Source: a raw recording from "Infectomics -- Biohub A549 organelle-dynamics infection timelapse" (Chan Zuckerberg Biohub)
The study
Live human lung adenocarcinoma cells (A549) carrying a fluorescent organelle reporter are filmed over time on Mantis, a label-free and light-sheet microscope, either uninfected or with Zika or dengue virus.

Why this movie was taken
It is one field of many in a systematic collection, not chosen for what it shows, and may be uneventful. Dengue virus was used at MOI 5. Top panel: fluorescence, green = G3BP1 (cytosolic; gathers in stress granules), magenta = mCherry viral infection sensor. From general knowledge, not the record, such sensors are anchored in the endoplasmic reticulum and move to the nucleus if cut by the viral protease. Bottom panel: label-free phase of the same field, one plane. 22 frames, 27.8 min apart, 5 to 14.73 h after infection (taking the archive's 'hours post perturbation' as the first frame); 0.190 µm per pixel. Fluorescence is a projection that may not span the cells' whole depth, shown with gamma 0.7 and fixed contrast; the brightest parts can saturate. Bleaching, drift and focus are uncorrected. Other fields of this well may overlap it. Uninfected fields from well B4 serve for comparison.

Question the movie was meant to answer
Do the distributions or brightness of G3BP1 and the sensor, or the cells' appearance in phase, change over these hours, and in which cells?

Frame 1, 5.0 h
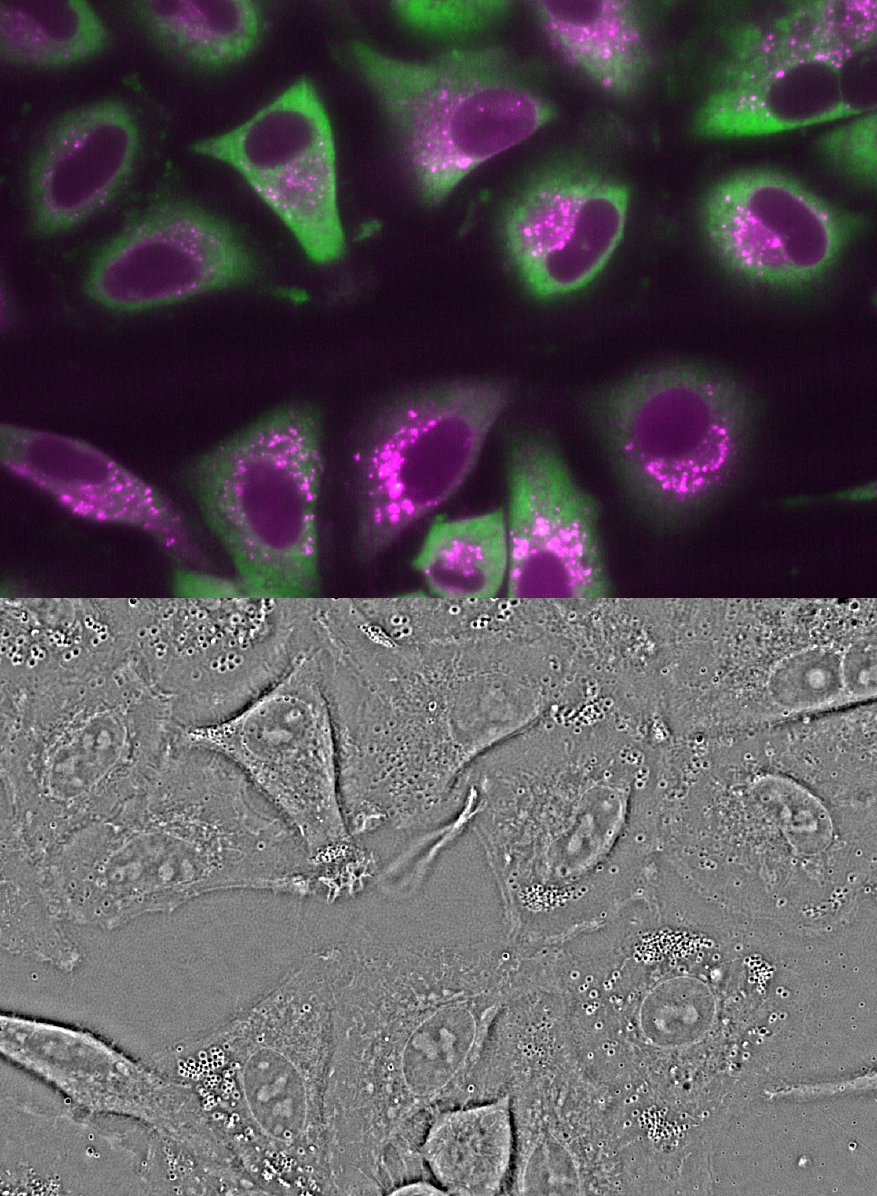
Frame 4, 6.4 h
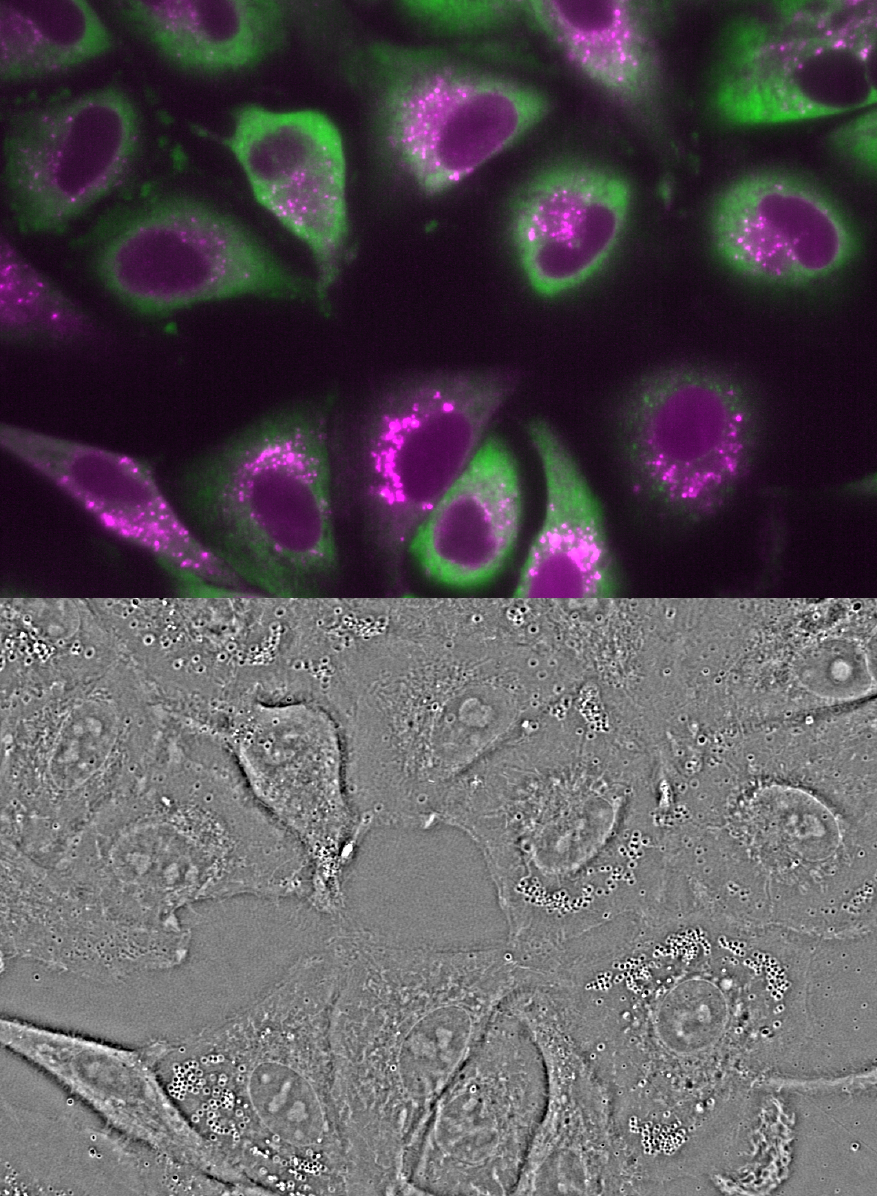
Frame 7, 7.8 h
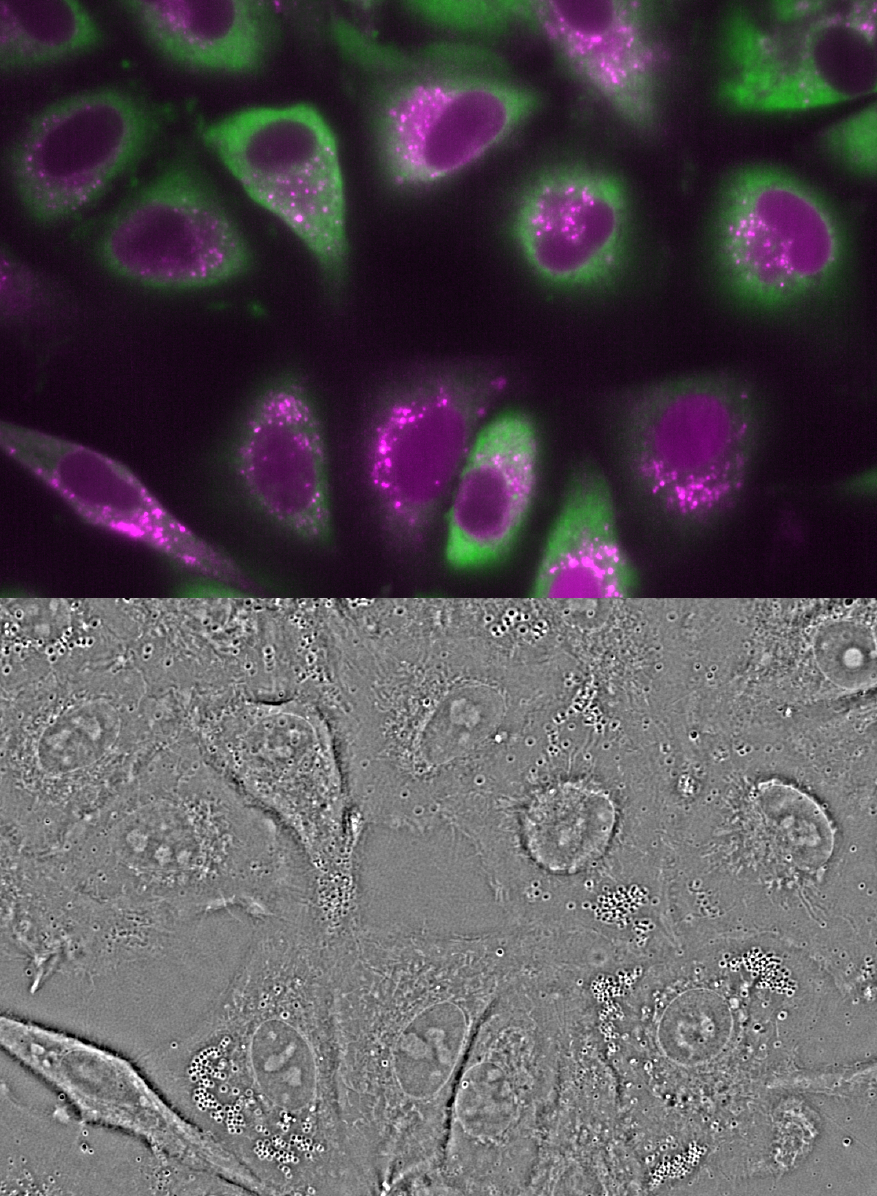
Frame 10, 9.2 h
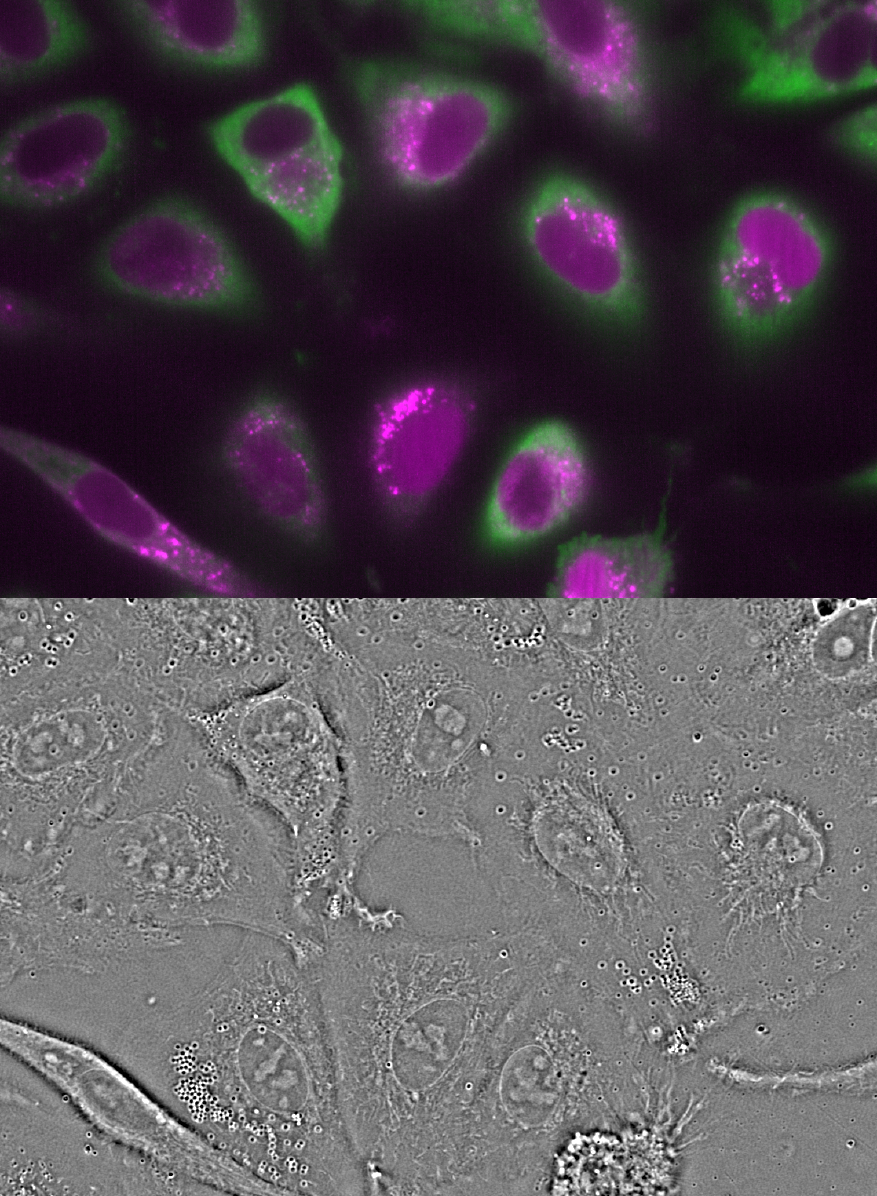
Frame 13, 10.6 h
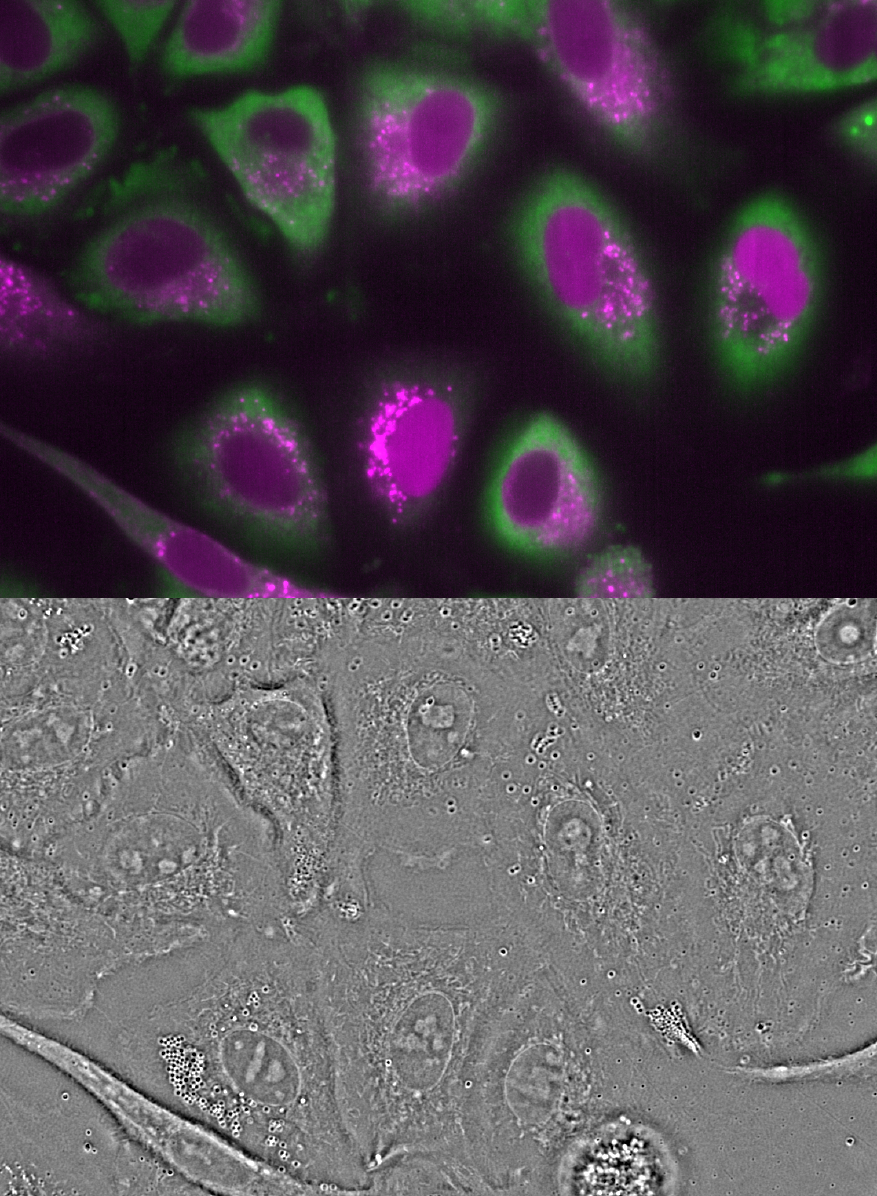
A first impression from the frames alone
The diffuse juxtanuclear sensor haze seems to fade in cells whose nuclei fill, while a dim-nucleus cell keeps or strengthens its haze. Seen: early on, the area beside the nucleus in both large cells holds a diffuse mCherry haze among the puncta. In the right-hand cell this area turns dark from about 9.6 h while its nucleus brightens, although the bordering puncta remain. The left-hand cell shows a weaker version later. The G3BP1-rich cell keeps a sensor-rich cloud beside a dim nucleus, and the cloud becomes more conspicuous after 11 h. Established: an ER-anchored sensor cut by the viral protease would lose its membrane pool as the nucleus gains. Inference: the haze, not the puncta, may be the cleavable pool, and its loss a second readout of cleavage. The haze-rich dim cell would then show that abundant sensor alone does not fill the nucleus. The background drop at 11.0 h adds contrast, but the right-hand zone darkens before it.

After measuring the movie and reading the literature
Membrane sensor haze drains as nuclei fill
In five of nine dengue-exposed cells whose nuclei filled with the infection sensor, the faint sensor haze beside the nucleus clearly faded while dots remained, and it faded in none of five uninfected cells, as expected if viral protease cuts the sensor off membranes, which was not tested.

An ER-anchored infection sensor should leave its membranes when viral protease cuts it. The first reader thought haze beside the nucleus fades in cells whose nuclei fill, while a dim-nucleus cell keeps it. No test of cutting, no ER marker and no raw stack was available, so what follows is about appearance; the cause is inferred.

At 5 h both large right-hand cells carry haze among bright puncta and a thin rim around the nucleus. As each nucleus brightens, rim and haze fade and dark gaps open between puncta. From first to last five frames, right-cell haze falls 35->14 and left-cell haze 45->19; puncta stay at 186->190 in one and dim 237->178 in the other.

These whole-movie figures need care. Black level drops at frame 14 in every movie, and in the main movie it lowers haze even in two cells that are not filling. I therefore looked only within stretches of constant black level. Five of nine filling cells (R, L, A, U, V), across three fields of one well, lose at least a quarter of their haze by both a ring and an outline-free annulus in at least one stretch; none of five uninfected cells does. In A, U and V this happens before the drop; in L after it; in R the ring falls before and both measures after.

Four filling cells do not pass. M's fall lies wholly across the drop and a mask change; Q and M are flat afterwards; E and C fall by the ring but not convincingly by the annulus. The G3BP1-rich cell keeps its haze overall (38->37) and a hand-placed disc brightens (78->124), but its ring haze then falls to 0.69 as its nucleus starts rising. It is weak evidence that abundant sensor does not fill nuclei; one uninfected cell with brighter haze and a steady dim nucleus is better.

The likeliest cause is ordinary sensor chemistry: haze is intact membrane-bound sensor, drained by cleavage. Cytoplasm thinning or displacement may add, since G3BP1 also falls in R, L, M and V, though not in U. The projection may miss part of the cell, so changes of height cannot be excluded. Haze is a less reliable readout than the nucleus. Total cell signal rises in filling cells, so drained haze probably does not alone supply it. That puncta escape the protease is a guess.

The nearest paper opened, PMC9640912, shows the same sensor design translocating in dengue infection from about 8 h and not in mock cells; PMC11203561 describes loss of network signal on cleavage. The finding is real in five cells but expected.

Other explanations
1. Black-level or contrast artefact: real, and it lowers haze in non-filling H and N. It can account for all of M's fall and part of the whole-movie ratios, but not the within-window falls of R, L, A, U, V. 5% for those five.
2. Projection, focus or cell height: the archive's projection may miss part of the cell, so flattening, rounding or nuclear movement could shift haze out of the sampled depth; raw stacks were not available. Not excluded; 8% as sole cause. Uninfected cells on the same schedule show no comparable loss, which also argues against bleaching.
3. Cytoplasm thinning or displacement by an organelle or viral-membrane zone: G3BP1 also falls in R (66->43), L (80->30), M (20->10) and V (22->16), but not U (60->64) and little in A (52->43); it falls in uninfected W (74->57). Possible contributor; 8% as sole cause.
4. ER remodelling, ERAD or ER-phagy removing sensor without cutting: does not explain nuclear filling alone. Not separable.
5. Measurement choice: cells hand-picked, 2.5-fold grouping and 25% criterion chosen after seeing data, mask method switching with brightness, V's early masks too small. The annulus avoids the mask problem only.
6. D as proof that abundant sensor alone does not fill nuclei: weak, because D's nucleus rises late. Uninfected W (haze 61->85, nucleus 27->29) is a better case, n=1.

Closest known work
Nearest: PMC9640912 (FlavER, opened). Same: ER-anchored NLS reporter moves to the nucleus in live dengue-infected cells from about 8 h, not in mock cells. Differs: U2OS, separate luminal ER marker whose perinuclear signal rises; in the passages read, loss of the cytoplasmic reporter is not quantified separately and no puncta are distinguished. Left as new here: only single-cell description of haze, rim and puncta behaving differently, in A549, without a mechanism test.
PMC11203561 (PLpro-ERNuc, opened). Same: after cleavage the green signal is 'no longer associated with the reticular network' and accumulates in the nucleus, ratio up about 14-fold. Differs: coronavirus protease.
PMC7600424 (RepER, opened). Same: incomplete translocation, attributed partly to uncleaved reporter on the ER. Differs: enterovirus.
PMC5697845 (DENPADS, opened). Same: dengue protease frees ER-held NLS-Cre. Differs: recombinase readout.

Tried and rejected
Large polar nucleus mask swallowed the juxtanuclear zone. Capped mask clipped big bright nuclei, leaking light into the ring: fell in R, L, A, U, V, not clearly in M, E, C. A check gave no output. Whole-movie ratios were the first headline; dropped as such after a check showed the black-level step lowers haze even in non-filling cells of the main movie. The earlier statement that controls show the step is harmless is withdrawn. General lag claim and V's absolute totals not used.

